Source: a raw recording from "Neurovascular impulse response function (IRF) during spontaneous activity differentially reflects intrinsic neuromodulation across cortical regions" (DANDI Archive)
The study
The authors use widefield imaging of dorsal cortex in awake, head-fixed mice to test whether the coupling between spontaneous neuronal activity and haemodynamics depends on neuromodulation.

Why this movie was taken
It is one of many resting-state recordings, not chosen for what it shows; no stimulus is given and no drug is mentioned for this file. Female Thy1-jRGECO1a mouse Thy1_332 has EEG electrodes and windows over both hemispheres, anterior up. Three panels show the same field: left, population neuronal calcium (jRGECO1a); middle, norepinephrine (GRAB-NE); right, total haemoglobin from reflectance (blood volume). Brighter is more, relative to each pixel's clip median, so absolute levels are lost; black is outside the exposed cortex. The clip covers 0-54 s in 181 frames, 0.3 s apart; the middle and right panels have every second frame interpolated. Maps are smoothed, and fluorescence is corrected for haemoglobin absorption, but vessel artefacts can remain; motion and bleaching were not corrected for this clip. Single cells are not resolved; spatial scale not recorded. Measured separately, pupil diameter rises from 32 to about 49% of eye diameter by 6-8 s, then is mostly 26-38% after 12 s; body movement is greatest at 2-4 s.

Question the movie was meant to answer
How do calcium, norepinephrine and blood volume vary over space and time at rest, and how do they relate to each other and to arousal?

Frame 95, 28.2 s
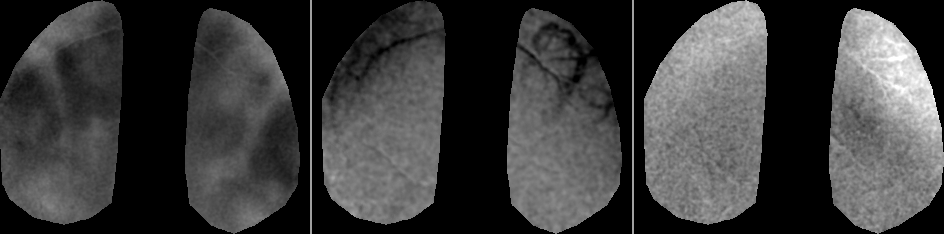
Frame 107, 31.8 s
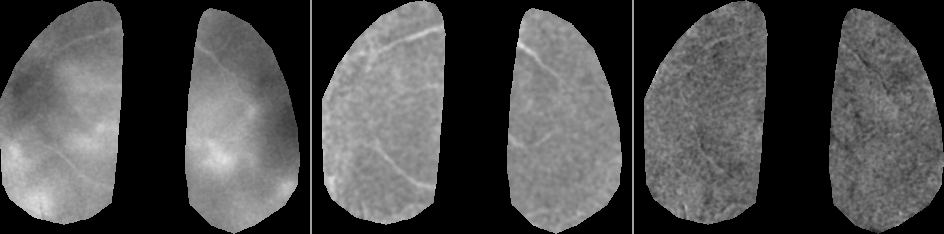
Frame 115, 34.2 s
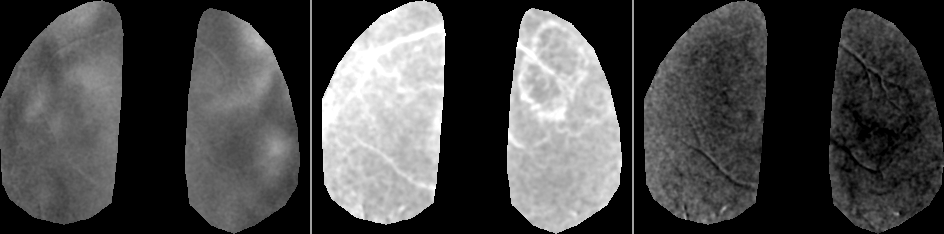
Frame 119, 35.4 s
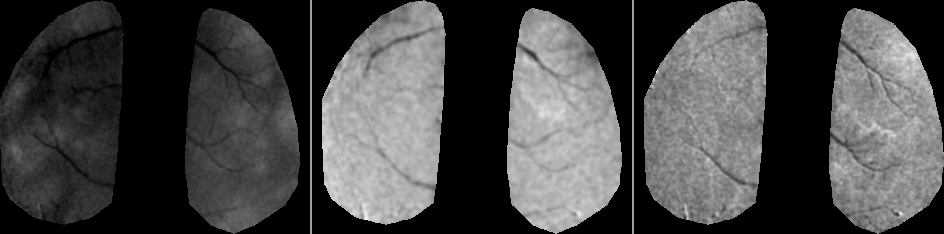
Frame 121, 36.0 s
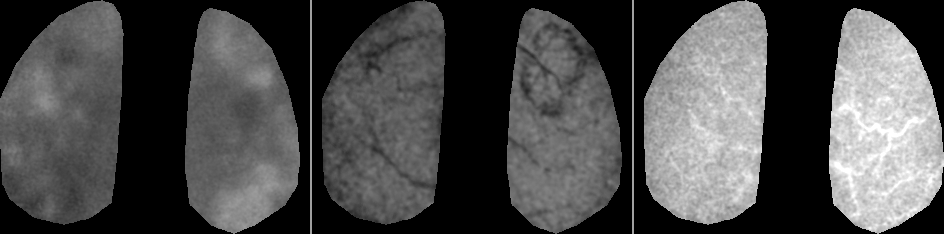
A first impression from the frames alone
A thin strip of neurons stays active between two silenced territories. Seen: at 28.2, 38.4, 41.4 and 50.7 s, and faintly at 39.9 s, a narrow calcium ridge lies at about the same position while cortex on one or both sides is low. At 41.4 s it directly borders a deep lateral trough. The lateral-medial activity border at 12.0 and 23.1 s falls near the same line. Established: the primary somatosensory-motor border and the dysgranular zones between body maps have different thalamic and callosal inputs. Inference: a border zone may escape the down-states of both neighbours, or be where activity passes between them. The ridge starts near a vessel bend, so an optical contribution needs excluding, although it looks wider than the vessel and has no clear twin in the norepinephrine panel.

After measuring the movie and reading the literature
A thin cortical strip with partly separate activity
In one resting mouse, in both of two recordings, a narrow slanted strip of cortex has activity partly different from its neighbours and in step with a mirror-image strip in the other hemisphere; two of three other mice, imaged on one side only, show a similarly shaped strip.

The reader saw a thin line of cortex that seems to stay active while territories on both sides fall silent. The line is real. In frames 95, 129 and 169, and in unlisted ones such as 56, calcium in a band 10-15 pixels wide stands about 0.8-1.8% dF/F above both flanks, within 2 pixels of one line in 5 of 5 measured events. The nearest parallel vessel is about 19 pixels away and norepinephrine fluorescence has no twin.

Several needed tests could not be run: no atlas or sensory map, no second bilateral mouse, no full recordings. Cause and area identity are therefore untested.

The strip is often darker than both neighbours too: 23 ridges against 18 troughs here, 25 against 11 in the second recording of this mouse. It is better described as a narrow territory with partly independent activity. Its left residual, after subtracting the flanks, matches a mirror-image oblique strip without lag. In the main movie r=0.65, partly selected because the right line was drawn from that correlation; in the second recording, with both lines already fixed, r=0.56 (largest shift-null value 0.21). That is 2 of 2 recordings but 1 mouse, and a neighbouring control seed also has a partner opposite, so mirror coupling is not special to the strip. Local blood volume follows about a second later on the left (0.44, null 0.24), only marginally in the second recording (0.25, null 0.23), more clearly on the right, and not convincingly in the other mice.

A similar oblique domain is clear in 2 of 3 other mice; the third, Thy1_306, is ambiguous in shape and fails on the line tested. Poor prediction by the flanks is specific to the strip in 2 of 4 mice.

The reader's idea keeps some support. When both flanks are low, ridges outnumber troughs 28 to 5 across four recordings from 3 of 4 mice, against the opposite pattern at flanking positions in this mouse. But no ridge appears in about 80% of those frames, Thy1_306 has none, and ridges also sit on active flanks, so strict sparing is too strong.

Could processing create it? Median subtraction, smoothing and the spatial filter can shift levels and make blobs with side-lobes, but not readily a synchronous mirror strip that recurs in a second recording. Wide-field light mixes depths, so layers are unknown; 0.3 s sampling hides fast waves; interpolated blood frames blur the lag. The 54 s excerpts limit event counts.

The course suits a dysgranular border zone, by inference only. The record does not mention it; the paper was not found. Nearest opened work shows bilateral spontaneous maps shaped by anatomy, so this is a new case of a known kind.

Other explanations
1. Border zone spared by neighbours' down-states (first reader): about 25% as the main account, and likely a real minor component of the explanation above. For: in low-flank frames ridges outnumber troughs 28 to 5 over four recordings of 3 mice (142 frames), while positions 12 px to either side in Thy1_332 show 0-2 ridges and 2-11 troughs per recording; low-flank shift CI 0.03-0.45% and 0.12-0.47%. Against: no ridge in about 80% of those low-flank frames; 0 of 33 in Thy1_306; ridges also occur on active flanks (5 ridges/1 trough of 33 here); troughs are nearly as common overall in the main movie; strip-on-flank slope is only slightly low (0.97, CI 0.91-1.01; second recording CI 0.93-0.99). Ridge counts had no permutation test, and flanks chosen for being low favour a ridge by regression to the mean.
2. Activity passing between territories: about 10%, may coexist. Event-averaged flanks give no consistent order (14 and 15 events), but 0.3 s sampling would miss fast waves.
3. Vessel or haemoglobin-correction artefact: about 3%.
4. Motion: about 2%. It would not give a mirror strip at a vessel-poor site; registration shifts were not measured.
5. Optical blur of two neighbours: about 5%. Blur alone gives values between the flanks, not above or below both.
Percentages are my judgement and overlap.

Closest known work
Nearest opened: PMC5328594 (passages), wide-field GCaMP motifs with homotopic bilateral signals and maps attributed to projection anatomy. Same principle; no thin border strip in the passages read. Left as possibly new: the narrow strip shape, its deviation above and below both neighbours, and the mirror strip.
PMC9243138 (passages): mouse dysgranular S1 beside the barrel field responds to noxious input and, citing earlier work, gets proprioceptive input and projects to motor cortex. Same: a separately behaving zone. Differs: evoked, not spontaneous or bilateral.
PMC10097678 (passages): wide-field forelimb proprioception; transitional and dysgranular zones as candidate area 3a. Differs: task-evoked.
PMC11177117 (passages): similar four-channel system; no strip in the passages read.
PMC7959694 (abstract only): S1 callosal axons project selectively to the S1/S2 border. Anatomy, and another border.
PMC6021490 (abstract only): horizontal axons crossing area borders in rat.
Vanni et al. 2017 and Mohajerani et al. 2013 were seen only as references and not opened; they are the likeliest places for a published map of the strip.

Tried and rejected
Failed or superseded: first transect regression (index out of range, rerun); first Hessian script, whose rerun gave a noisy map that does not single out the strip; first ICA plots mis-scaled, and after rescaling an elongated strip component appears in the main movie but not in the second recording; panel offsets corrected in a check.
Against the reading: HbT follow-up in other mice is weak or confounded (0.21 at 2.1 s; 0.35 at 1.5 s on a different seed; 0.2 only at 3 s). Left HbT in the second recording is marginal. The right HbT peak is broad and later (0.9-2.4 s). The control seed 13 px medial has homotopic coupling too. Thy1_306 fails on the chosen line, placed from one of several weak candidates. Strip local NE shows no clear relation.

